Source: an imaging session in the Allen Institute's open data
# Sparing with pictures, driven hard by a film: six somatostatin cells in mouse visual cortex

For an hour, a mouse watched about 4,600 flashes of eight pictures it had never seen before. Three inhibitory neurons in a higher visual area barely responded. Then a short film began, and they became intensely active, one of them reaching six times its resting brightness at the same scene again and again. Three cells of the same class in primary visual cortex did answer the pictures, but each followed its own rule. One answered most strongly when the picture changed. One answered late, and answered the second flash of a picture better than the first. One seemed to be suppressed by running but was mostly following the position of the eye.

These are six cells in one mouse on one day. They show what such cells can do, but not how common each behaviour is.

## The circuit and the experiment

Somatostatin (Sst) neurons are a major class of cortical inhibitory cell. Many collect excitation from surrounding pyramidal neurons and return inhibition to pyramidal dendrites. Two facts from other work shape what to expect of them. First, the excitatory synapses they receive facilitate, growing stronger during a train of spikes, so Sst cells are recruited late and by sustained activity (Berger et al., 2010, in rat slices). Second, they are inhibited by another class, the VIP cells, which in the task used here are driven by new pictures and suppressed by familiar ones (Garrett et al., 2020). Sst cells themselves become more active as a stimulus grows familiar over days (Hayden et al., 2021).

The mouse was a six-month-old male whose Sst cells made the calcium indicator GCaMP6f. It was head-fixed on a wheel. Three cells were followed 298 µm deep in primary visual cortex (V1), and three at 215 µm in the lateromedial area (LM), about 11 times a second. The V1 cells are named here for their habits: the change cell, the sustained cell and the late cell. Activity is given as the rise in fluorescence, as a percentage of its resting level. Responses to a flash are counted from the level just before it, and ± marks a standard error.

A picture appeared for 250 ms every 750 ms and repeated until it was swapped for another. Licking after a swap earned water. The mouse had learned this with other pictures, and this was its first day with the new set. After the hour came five minutes of grey screen and ten showings of a 30-second film.

The mouse worked only at first. It caught 25 of 30 changes in the first ten minutes, but 2 of 239 after minute 20. It did not become drowsy: its pupil widened by about 8%, and it took to sprinting in bouts roughly every half minute.

## The LM cells nearly ignored the pictures but not the film

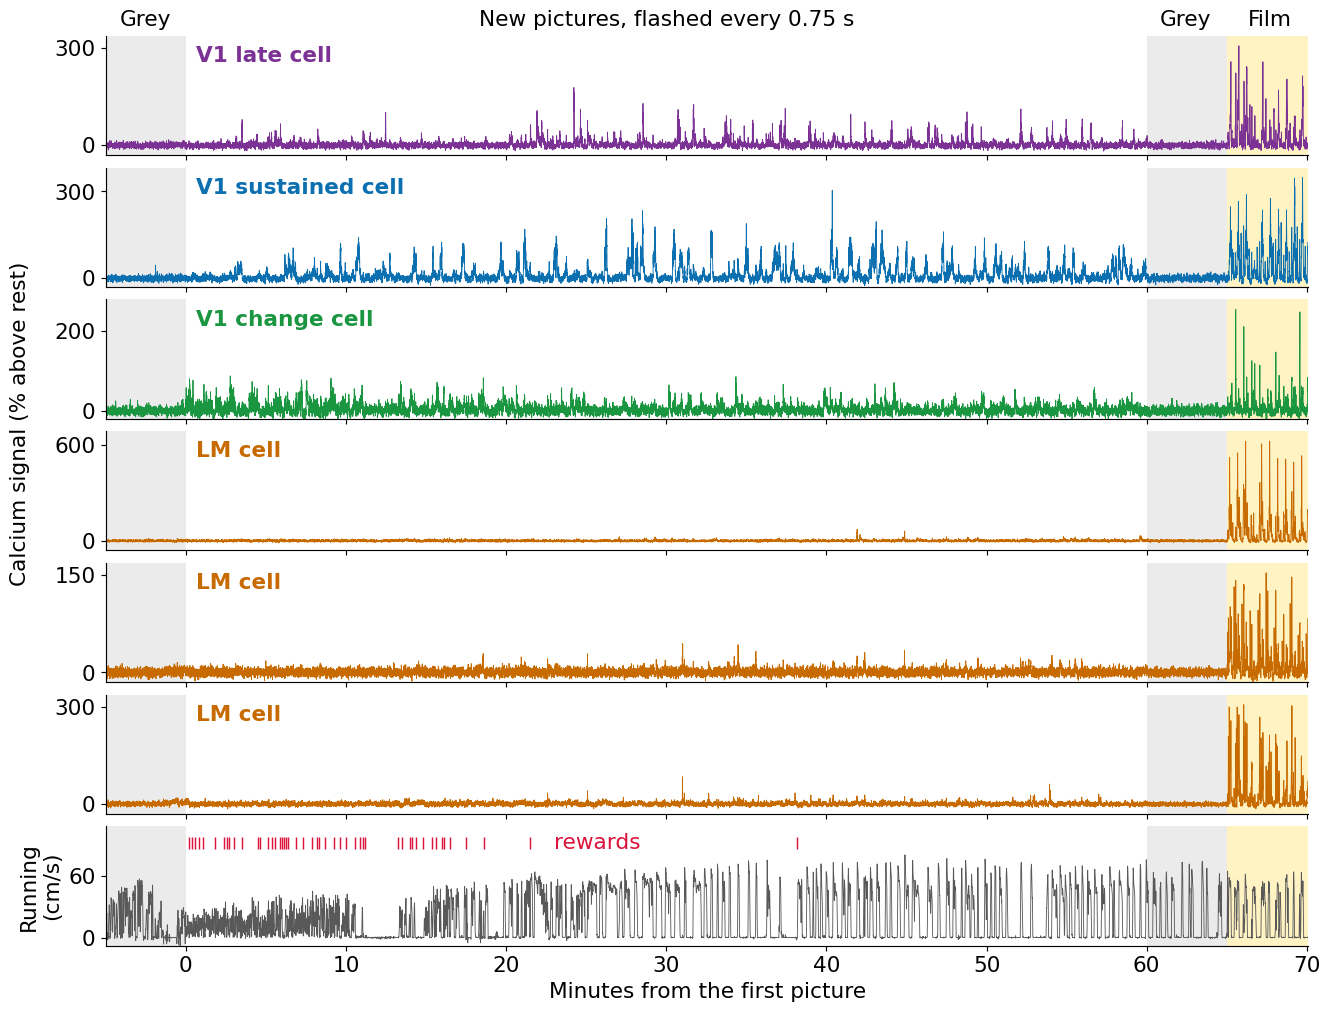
The three LM cells answered even their best picture with average rises of only 2–3%. At their best moments in the film they averaged 105%, 182% and 514%. In the whole hour of pictures, none spent as much as two seconds more than 50% above rest. In five minutes of film they spent 33 to 113 seconds there.

The V1 cells also preferred the film, by a smaller margin. Their best pictures gave 7%, 21% and 44%, and their film peaks were 178%, 129% and 250% respectively. The sustained cell's largest picture response, near 300%, came close to its largest in the film. Two V1 cells dimmed after minute 40, probably as the focus drifted, so their film values are approximate. All six cells were almost silent on the grey screen.

The contrast in LM does not come from a slow improvement in the recording, because the cells were still quiet in the last minutes of pictures. Nor is it glow from surrounding tissue or stray screen light, which were subtracted. Selection may exaggerate it: cells are found by their activity, and these LM cells might have been missed without the film. Several other cell bodies were visible but had no traces.

Two mechanisms may contribute. A film supplies seconds of continuous, moving input, which suits facilitating synapses far better than a quarter-second flash does, and also lets calcium accumulate. The pictures were also new, whereas the film had presumably been shown in earlier sessions, so VIP cells may have held Sst cells down during the pictures. This session cannot separate content, movement, duration and familiarity. It does show that an Sst cell that looks unresponsive in the task can have a very large working range.

## Each cell followed the film, and so did the mouse

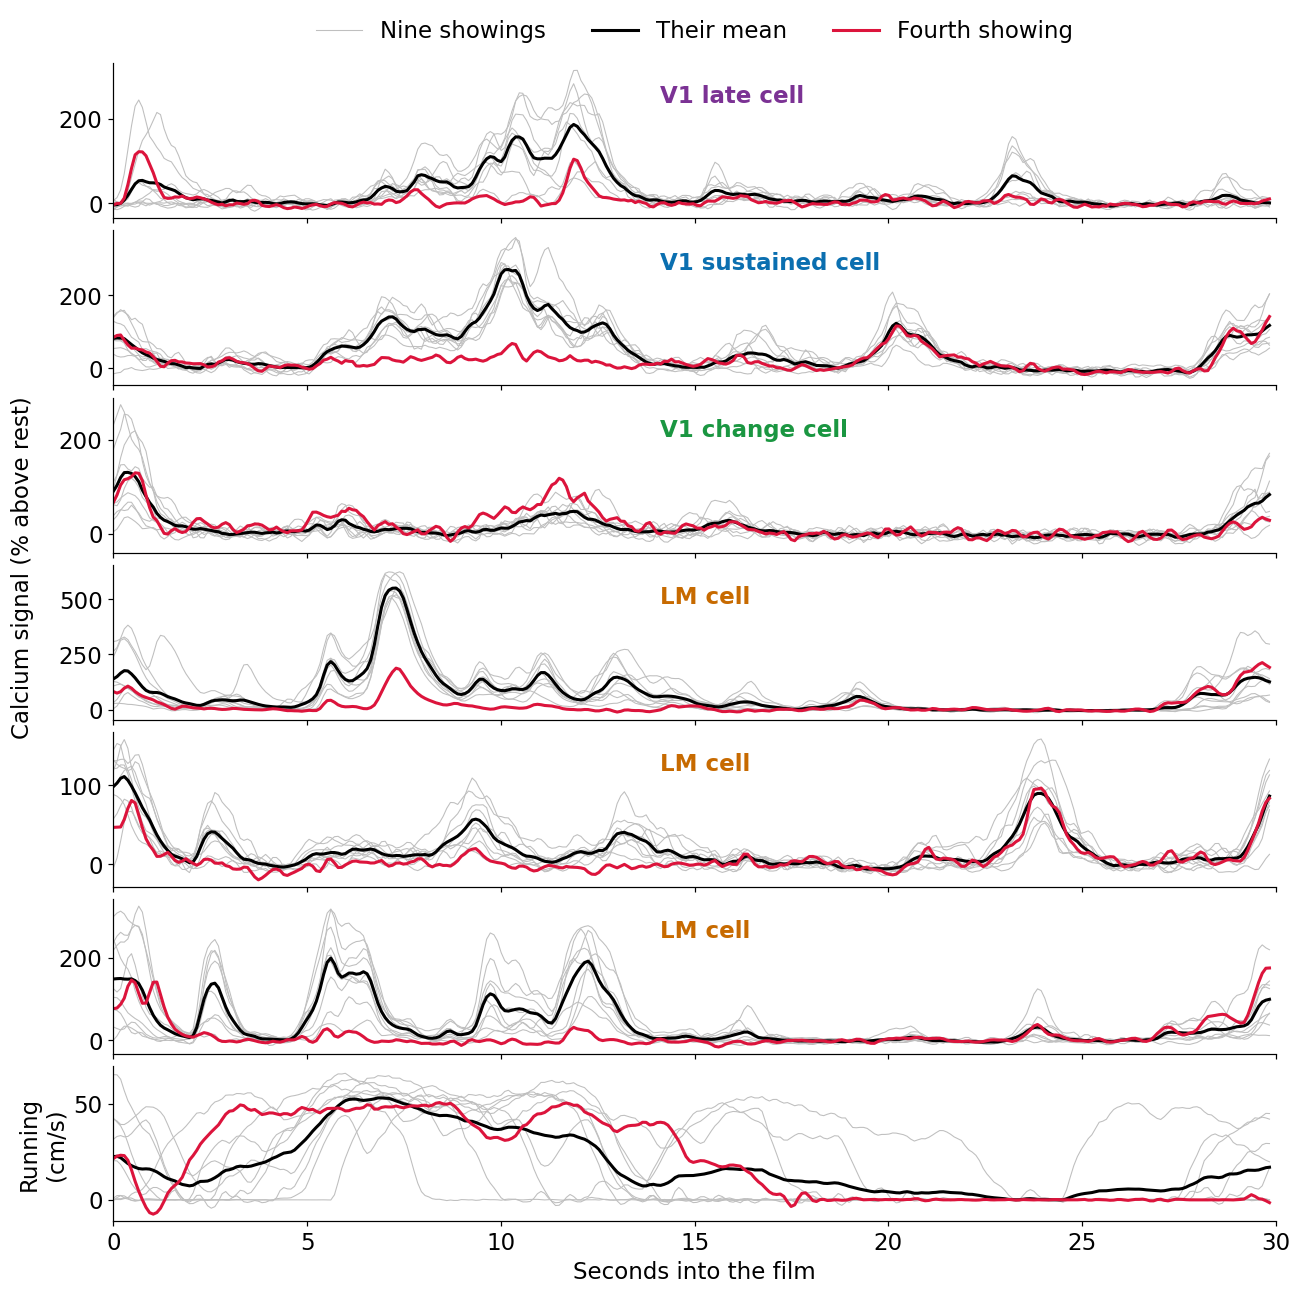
Each cell had its own sequence of preferred moments and repeated it. Single showings correlated with one another at 0.62–0.80, against at most 0.25 when they were shifted randomly in time. The cells were not copies of one shared signal: their average time courses correlated at between 0.11 and 0.69. Their different peaks suggest that each samples a different set of excitatory neurons.

Unexpectedly, the mouse's running locked to the film too. It was running at 6–8 seconds on all ten showings, at about 51 cm/s, and was still at 23 seconds on all ten. Position in the film accounted for half the variance in speed. Earlier stretches of running, cut into the same 30-second pieces, never exceeded 26%. The film seems to have captured a rhythm of bouts that the mouse already had.

Running might therefore have posed as vision, but it does not explain the sequences. A cell's average on the other showings predicted 49–71% of its variance on a given showing, while speed accounted for at most 18%. One LM cell gave one of its largest responses near 24 seconds, with the mouse still every time. Running did matter to the late cell, whose main response was only a third as large on the two showings when the mouse had already stopped. On the grey screen just before the film, running changed no cell's signal by as much as one percentage point. This differs from a report that running raises the activity of most Sst cells on a grey screen (Dipoppa et al., 2018), although weak firing could have gone undetected here.

The LM responses faded over the five minutes. From the first three showings to the last three, the LM cells lost 38–62% of their activity, and they declined even in a scene where running speed was matched. In V1 the late cell lost 48%, partly on a showing when the mouse stopped early, and the other two lost nothing. Adaptation of the input to LM is a plausible cause. The direction is the opposite of the growth with familiarity reported over days.

## Once, five cells in two areas went quiet together

The fourth showing, in red above, was different. Between 5 and 13 seconds, normally the most active stretch, five of the six cells gave only 1–21% of their usual response. For each of them it was the weakest of the ten showings. The sixth, the change cell, gave its strongest response to that stretch, 2.3 times the usual. By 20 seconds the large responses were back.

The mouse was running as usual, at 45 cm/s against 41 on other showings, and its eye was open. A simple loss of focus is unlikely, since one cell grew brighter only 70 µm from one that fell quiet. The episode began just after an abrupt backward step and an eye movement.

One guess is a brief alerting signal, delivered through VIP cells to both areas, that silenced most Sst cells and released one. But 23 other backward steps during the pictures brought no comparable silencing in V1. Another is that the view changed. Until about 13 seconds the eye sat roughly 3% of its width from its usual running position, although a similar offset on the eighth showing quieted only one cell. This was a single event and its cause is unknown. It shows that even very reliable Sst responses can fail in two areas at once for about ten seconds.

## One V1 cell answered 130 ms after the others

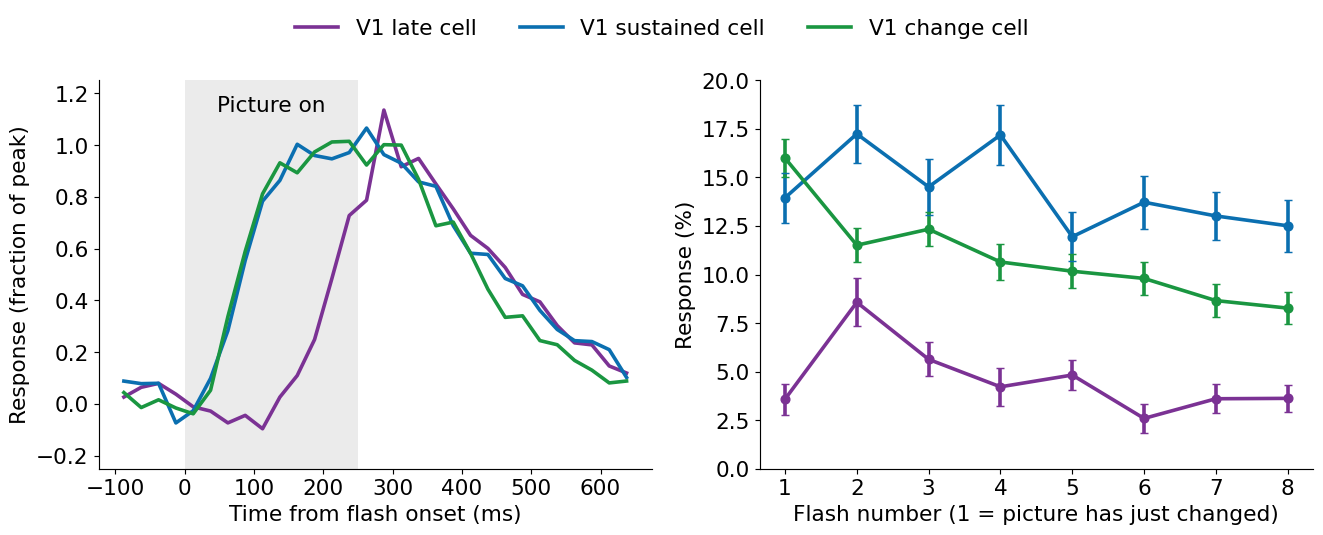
The change cell and the sustained cell reached half their peak response 77 and 81 ms after a picture appeared. The late cell took 214 ms (95% interval, 205–223 ms). Faint screen light reaching the microscope marked each flash and confirmed the timing to about 25 ms.

The delay belonged to the cell more than to the picture. It was 194–228 ms for each of the six pictures that drove it, and nearly the same during running and rest. The rise began while the picture was still on, so it was not a response to the picture vanishing.

If these cells share targets, pyramidal dendrites would receive two waves of Sst inhibition, the second arriving as a brief stimulus ends. The late cell behaves as expected if facilitating synapses must build up before it fires. The two fast cells show that not all Sst cells need such a delay. They may have stronger input or a lower threshold.

## One cell favoured the first flash, another the second

The change cell adapted in the familiar way, as the right-hand panel shows. It gave 16% to the first flash of a changed picture, 12% to the second and 9% to the fifth through eighth. The first flash beat the later ones for all eight pictures. The advantage persisted after the mouse stopped working, at 14% against 7%, so it required neither licking nor reward.

The late cell gave nothing extra at the moment of change. It gave 3.6% to the first flash, about the same as to a picture repeated many times. On the second flash it gave 8.6%, on the third 5.6%, and then it settled back. The second flash beat the first for all eight pictures, and none of several thousand shifts of the stimulus sequence produced so large a second-flash response. The peak was just as clear late in the session, when speed, pupil size and eye position were nearly identical on the two flashes.

The sustained cell leaned the same way, rising from 14% to 17%, and then kept responding with little loss. One LM cell also peaked on the second flash of its two best pictures, though that signal was small.

Opposite forms of adaptation among Sst cells are known from prolonged stimulation (Heintz et al., 2022). Here they split the response to one event into two steps, three-quarters of a second apart. The change cell probably inherits adaptation from its excitatory inputs. For the late cell, one guess is that the first flash primes facilitating synapses and the second exploits them before the input adapts. Another is that VIP cells mask the first response.

None of the six cells signalled a missing picture. When a flash was omitted, which happened 192 times, activity simply continued to fall. Nor did the pause refresh the V1 cells. Allowing for calcium left over from earlier flashes, the change cell answered the next flash as usual, while the late and sustained cells gave about 3 and 5 points less. Those two may depend on priming by the previous flash.

## An apparent effect of running was an effect of gaze

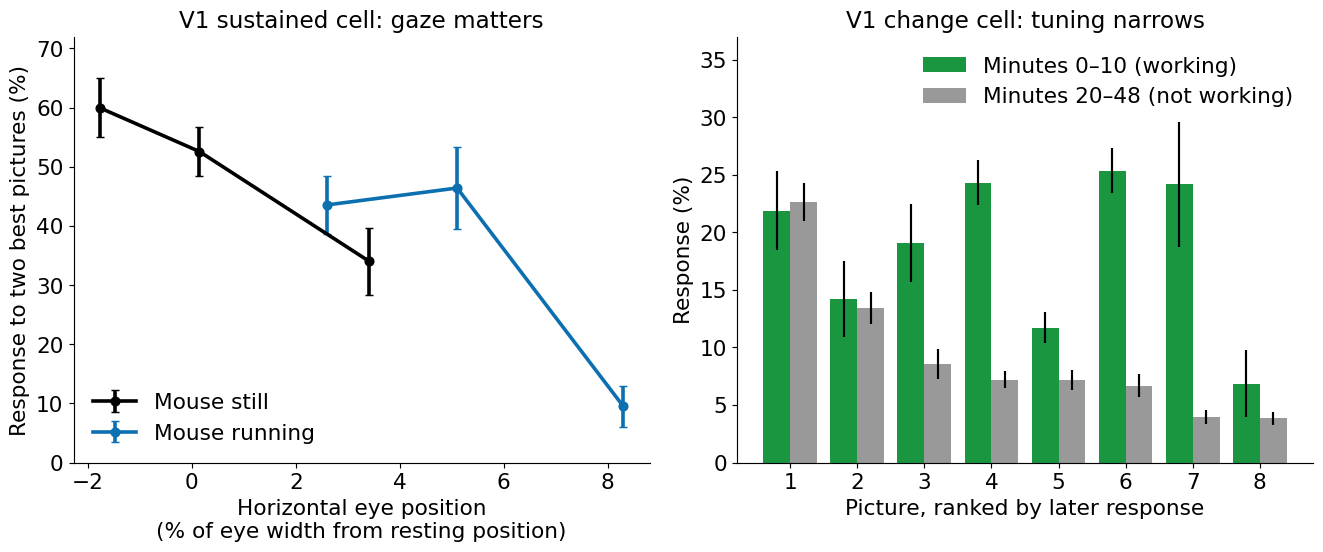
The sustained cell was selective. It gave 44% and 26% to two pictures and less than 9% to each of the others. From minute 20, when the mouse had stopped working, to minute 48, when eye tracking became unreliable, its response to those two pictures averaged 49% at rest and 33% during running. This looks like the classic circuit in which running excites VIP cells and they inhibit Sst cells.

However, when this mouse ran, its eye shifted sideways by about 5% of the eye's width and stayed there. The cell followed the eye even when the mouse was still, falling from 60% to 34% as the eye moved toward its running position (left panel). With eye position taken into account, running no longer suppressed it: the effect went from −15 ± 5 points to +9 ± 6.

Picture identity alone predicted about 41% of the cell's flash-to-flash variance in held-out stretches of the session. Adding pupil size raised this to 43%, adding running to 44%, and adding eye position to 53%.

The likely mechanism is simple. Moving the eye slides a different part of the picture over the cell's receptive field. Although Sst cells pool many inputs, this one seems sensitive to a modest displacement of the scene. Receptive fields were not mapped, so an internal signal tied to eye position remains possible.

The late cell went the other way, from 2.9% at rest to 7.6% during running. Eye position accounted for about half of that, and the remainder was uncertain. The change cell hardly differed between rest and running, although with eye position taken into account it gave 3–4 points less during running.

## The change cell narrowed its tuning over the first twenty minutes

In the first ten minutes the change cell answered five pictures about equally well. Later it had one clear favourite (right panel). Its response to four of the five fell from 24% to 6%, while its response to the fifth held at 22–23%. The narrower tuning persisted to the end of the hour.

Bleaching or drift should have weakened the responses to all pictures together. Gaze does not explain the loss either, since it was just as large at matched eye positions. The response to the four pictures was already down to 10% in minutes 10–20, when the mouse was still catching 17 of 38 changes.

Some of the cell's inputs may have habituated as the pictures lost their novelty. Or the cell may have received a broad extra drive while the mouse was engaged, and kept only its strongest visual inputs afterwards. A smooth decline with time accounted for 51% of the variation between runs of these pictures, and the rate of reward for 45%. Novelty and engagement faded together, so the session cannot choose between these guesses.

Meanwhile the sustained cell's response to its two best pictures doubled, from 19% to 42%. That resembles the growth of Sst activity with familiarity. But about two-thirds of the increase could be attributed to eye position, since the working mouse held its eye near the running position. Only 7 ± 3 points remained for learning or a change of state.

## What the six cells suggest

Being neighbours did not make these cells alike. The change cell and the sustained cell lay 70 µm apart. They preferred different pictures, adapted differently and moved in opposite directions over the hour. Their film responses correlated at 0.34, whereas the most distant V1 pair, 280 µm apart, correlated at 0.69.

Flash-to-flash fluctuations correlated at 0.06 or less in all 15 pairs, but much of that variation, and nearly all of it in LM, was measurement noise. When the film drove them, the LM cells did fluctuate together. Their departures from the usual response correlated at 0.26–0.60, against 0.01–0.24 in V1, even with the fading and the fourth showing set aside.

Sst cells comprise many molecular subtypes, and inhibitory subtypes differ in how they follow brain state (Bugeon et al., 2022). The cells here may belong to different ones, but their subtypes are unknown. In this mouse, brief new pictures recruited the three V1 cells, each with its own timing and preferences. A continuous film recruited all six, and revealed how little of the LM cells' range the task had used.

